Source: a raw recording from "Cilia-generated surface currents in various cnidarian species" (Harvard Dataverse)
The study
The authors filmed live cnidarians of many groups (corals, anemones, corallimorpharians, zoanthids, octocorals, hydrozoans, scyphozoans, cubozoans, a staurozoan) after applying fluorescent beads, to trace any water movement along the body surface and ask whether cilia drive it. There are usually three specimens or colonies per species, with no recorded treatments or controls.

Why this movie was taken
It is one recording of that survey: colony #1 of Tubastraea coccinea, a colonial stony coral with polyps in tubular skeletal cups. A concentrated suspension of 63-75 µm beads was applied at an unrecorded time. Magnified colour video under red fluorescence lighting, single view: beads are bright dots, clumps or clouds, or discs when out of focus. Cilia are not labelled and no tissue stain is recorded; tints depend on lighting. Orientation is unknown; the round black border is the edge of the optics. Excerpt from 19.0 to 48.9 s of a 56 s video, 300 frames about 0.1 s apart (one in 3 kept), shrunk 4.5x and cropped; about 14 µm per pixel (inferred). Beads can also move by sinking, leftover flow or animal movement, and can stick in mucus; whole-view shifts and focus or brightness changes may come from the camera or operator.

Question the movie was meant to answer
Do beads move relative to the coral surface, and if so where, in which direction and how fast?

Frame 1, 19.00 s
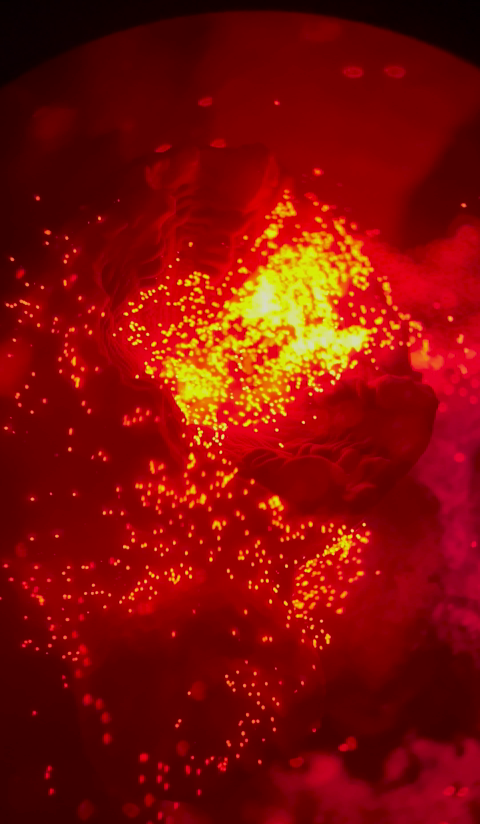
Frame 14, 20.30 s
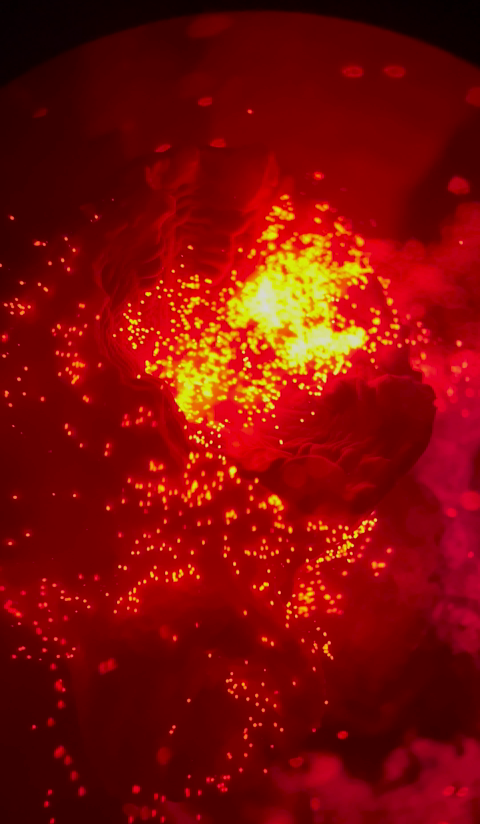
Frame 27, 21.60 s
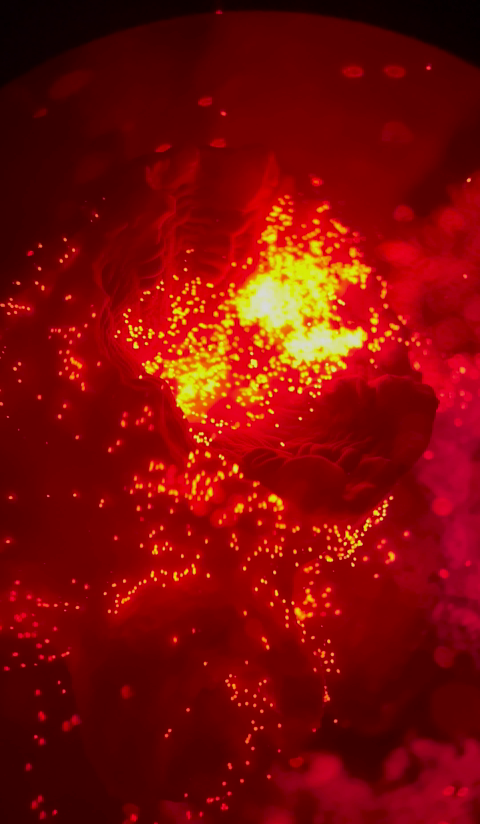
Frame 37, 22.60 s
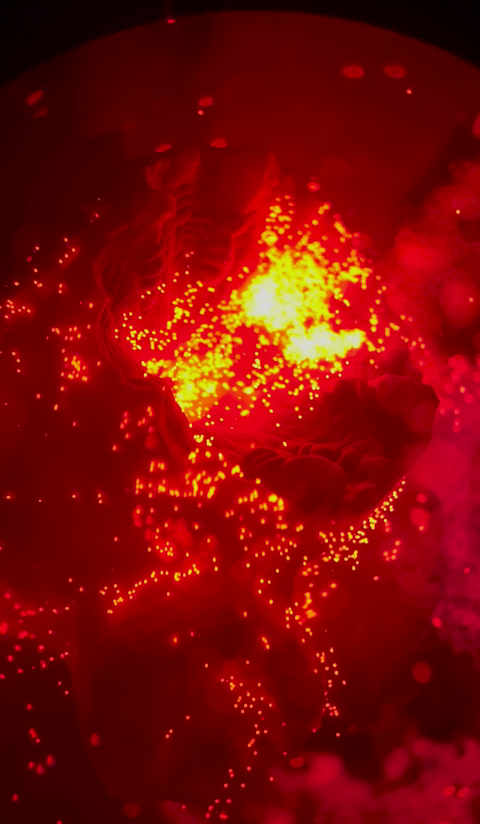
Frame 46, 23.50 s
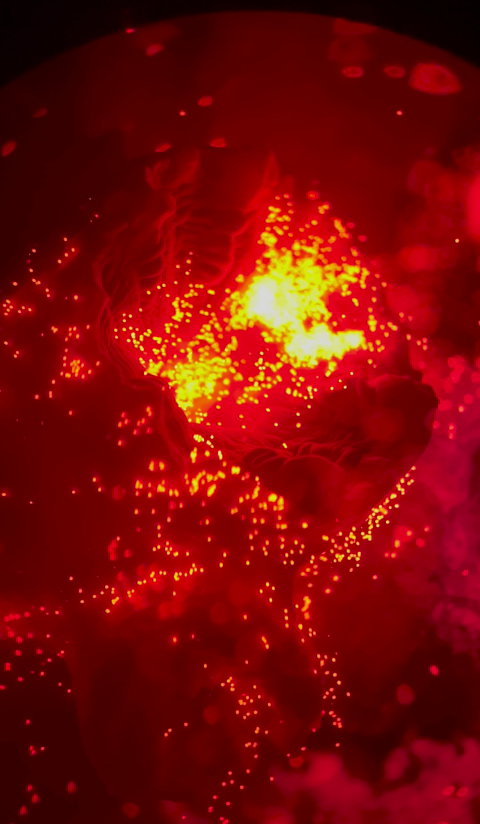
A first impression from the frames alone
Beads converge from several sides into a compact two-lobed heap over non-moving tissue, and the inward drift fades while the overhead current does not. In the frames, a loose bead sheet becomes a saturated two-lobed core with bare tissue around it. By the notes, covered area falls from about 4.1 to 1.7 mm², and drift in the strip falls from about 0.09 to 0.02-0.03 mm/s, while suspended beads still pass at roughly 0.7-1.1 mm/s at the end. The folds hold, so muscle is a poor driver. Opposed directions, and decay without a matching fall in the current, argue against bulk flow pushing the beads. Ciliary transport of mucus is the likeliest inference. The decay could mean that the supply of loose beads ran out, that mucus jammed, or that beads finished settling into a hollow. These are different mechanisms and the movie does not separate them.

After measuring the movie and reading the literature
Coral surface streams gather beads into a heap
On one sun coral polyp, loose beads glide in from several sides over still tissue and pile into a two-part heap; the slowdown is mostly because fewer beads are still moving, though in most places the moving beads slow somewhat too.

The tests that would name the cause were not possible: cilia were not arrested, no inert polyp was filmed, and there is no side view. One test I could run, whether moving beads keep their speed in the other colonies, came out against a steady stream in both.

What is seen is plain. On one polyp of the sun coral Tubastraea coccinea, a loose bead sheet contracts over 30 s into a saturated two-lobed heap. Cover falls from 4.11 to 1.74 mm², though area is not a bead count. The lobes were already begun at frame 1, and the excerpt misses their start and end. Tissue folds move only one to three pixels. Early on 580 of 786 disc tracks go inward, from all eight sectors; 115 tracks enter the heap and 9 leave. Overhead beads pass at 0.6-0.8 mm/s toward lower left throughout, against the main lane.

The fade is real but not one uniform slowing. The moving share of disc beads halves, 0.64 to 0.33, while moving beads go only from 0.088 to 0.079 mm/s. In one lane feeding the heap, speed stays at 0.105, 0.114 and 0.103 mm/s, and this holds for isolated beads, so crowding and false links did not make it. Against that, the lane's inward part drops from 0.075 to 0.054, the whole left region slows from 0.086 to 0.071, and moving beads slow on the rest of the disc and the rim. The rim strip falls from 0.09 to 0.03, as quoted, but was not heading for the heap. So stopping beads explain much of the fade, and some true slowing remains.

Repetition is partial. Cover and outer speed fall in 2 of 2 other colonies. Early convergence is clear in colony 2 (83 of 94 tracks) and absent as a net trend in colony 3 (260 of 503). Neither forms such a heap.

Ciliary streams are the likeliest motor by inference, as the authors conclude for this species. Sinking into a hollow stays open: the beads can sink at up to 0.167 mm/s, close to these speeds. Two collecting sites and reversals in 35 of 212 tracks weigh against it. Jamming, supply and weakening drive cannot be cleanly parted.

The nearest paper I opened is the source, PMC13111671. It already reports strong currents here carrying beads toward or away from the mouth, filmed until movement ceased or the surface cleared. Only the local time course is additional, so I score this low.

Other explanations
(a) Sinking or rolling into a hollow: about 17% as main driver. For: beads of 1.09 g/cm³ sink at up to 0.167 mm/s, and only 9% of moving disc steps are faster. Fading as beads finish settling fits. Against: reversals in 35/212 tracks, two collecting sites, a lane at 0.10 mm/s for 30 s; a steady slope could still give such a lane.
(b) Overhead flow or an eddy from it: about 9%. For: the flow persists, and near-surface flow was not measured. Against: opposed inward directions; main lane against the drift.
(c) Muscle: about 2%. Against: folds hold.
(d) Other or mixed causes: about 2%.

Causes of the fade (separate question, can act together):
- beads coming to rest and fewer left to arrive: main part, about 65%;
- jamming or mucus trapping: about 25% as main part; not visible;
- weaker ciliary drive or residual flow dying down: about 10% as main part. For: moving beads slow in both other colonies and outside the lane. Against: lane speed.

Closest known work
PMC13111671 (opened): nearest. Same dataset and species, same transport toward or away from the mouth. Left as new: a time course in one colony of bead cover, moving share and speed by place.
PMC7200650 (not opened; opening of abstract): Porites ciliary vortices with natural and arrested cilia; has the missing control, different question.
PMC13319206 (not opened; abstract): ciliary surface flow in black corals.
PMC4740404 (not opened; abstract): Lophelia mucus in particle removal and feeding.
PMC8795188 (not opened; abstract): microplastic and sediment clearing in Stylophora.
Yonge, and Lewis & Price 1976: originals not opened; cited in PMC13111671 for cleansing currents and flow toward or away from the mouth.

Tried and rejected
- Drift, duplicate frames, brightness: small fold shift, no identical consecutive frames, mean red 129 to 110; cannot create the motion.
- Averaging: distance rings gave a smooth fade; separating places and moving beads showed much of it is mixing of resting and moving beads.
- Wrong links in dense areas: lane speed survives in isolated beads (more than 5 px apart), and 0.5 s half-steps agree in direction (median cosine 0.96). The link limit is 0.35 mm/s and 0.8% of steps exceed 0.25.
- Cut-offs above 0.04 mm/s select moving beads and can hide slowing; all-bead values are therefore given too.
- A steady whole left stream: tested and rejected. Repeat of steady moving speed: tested, 0 of 2.
- Disc-wide ciliary shut-down as the sole cause: disfavoured by the lane only.
- Excerpt: 19-48.9 s of 56 s; the start of the heap and any later stop or swallowing are outside it.
- Searches found no closer paper.

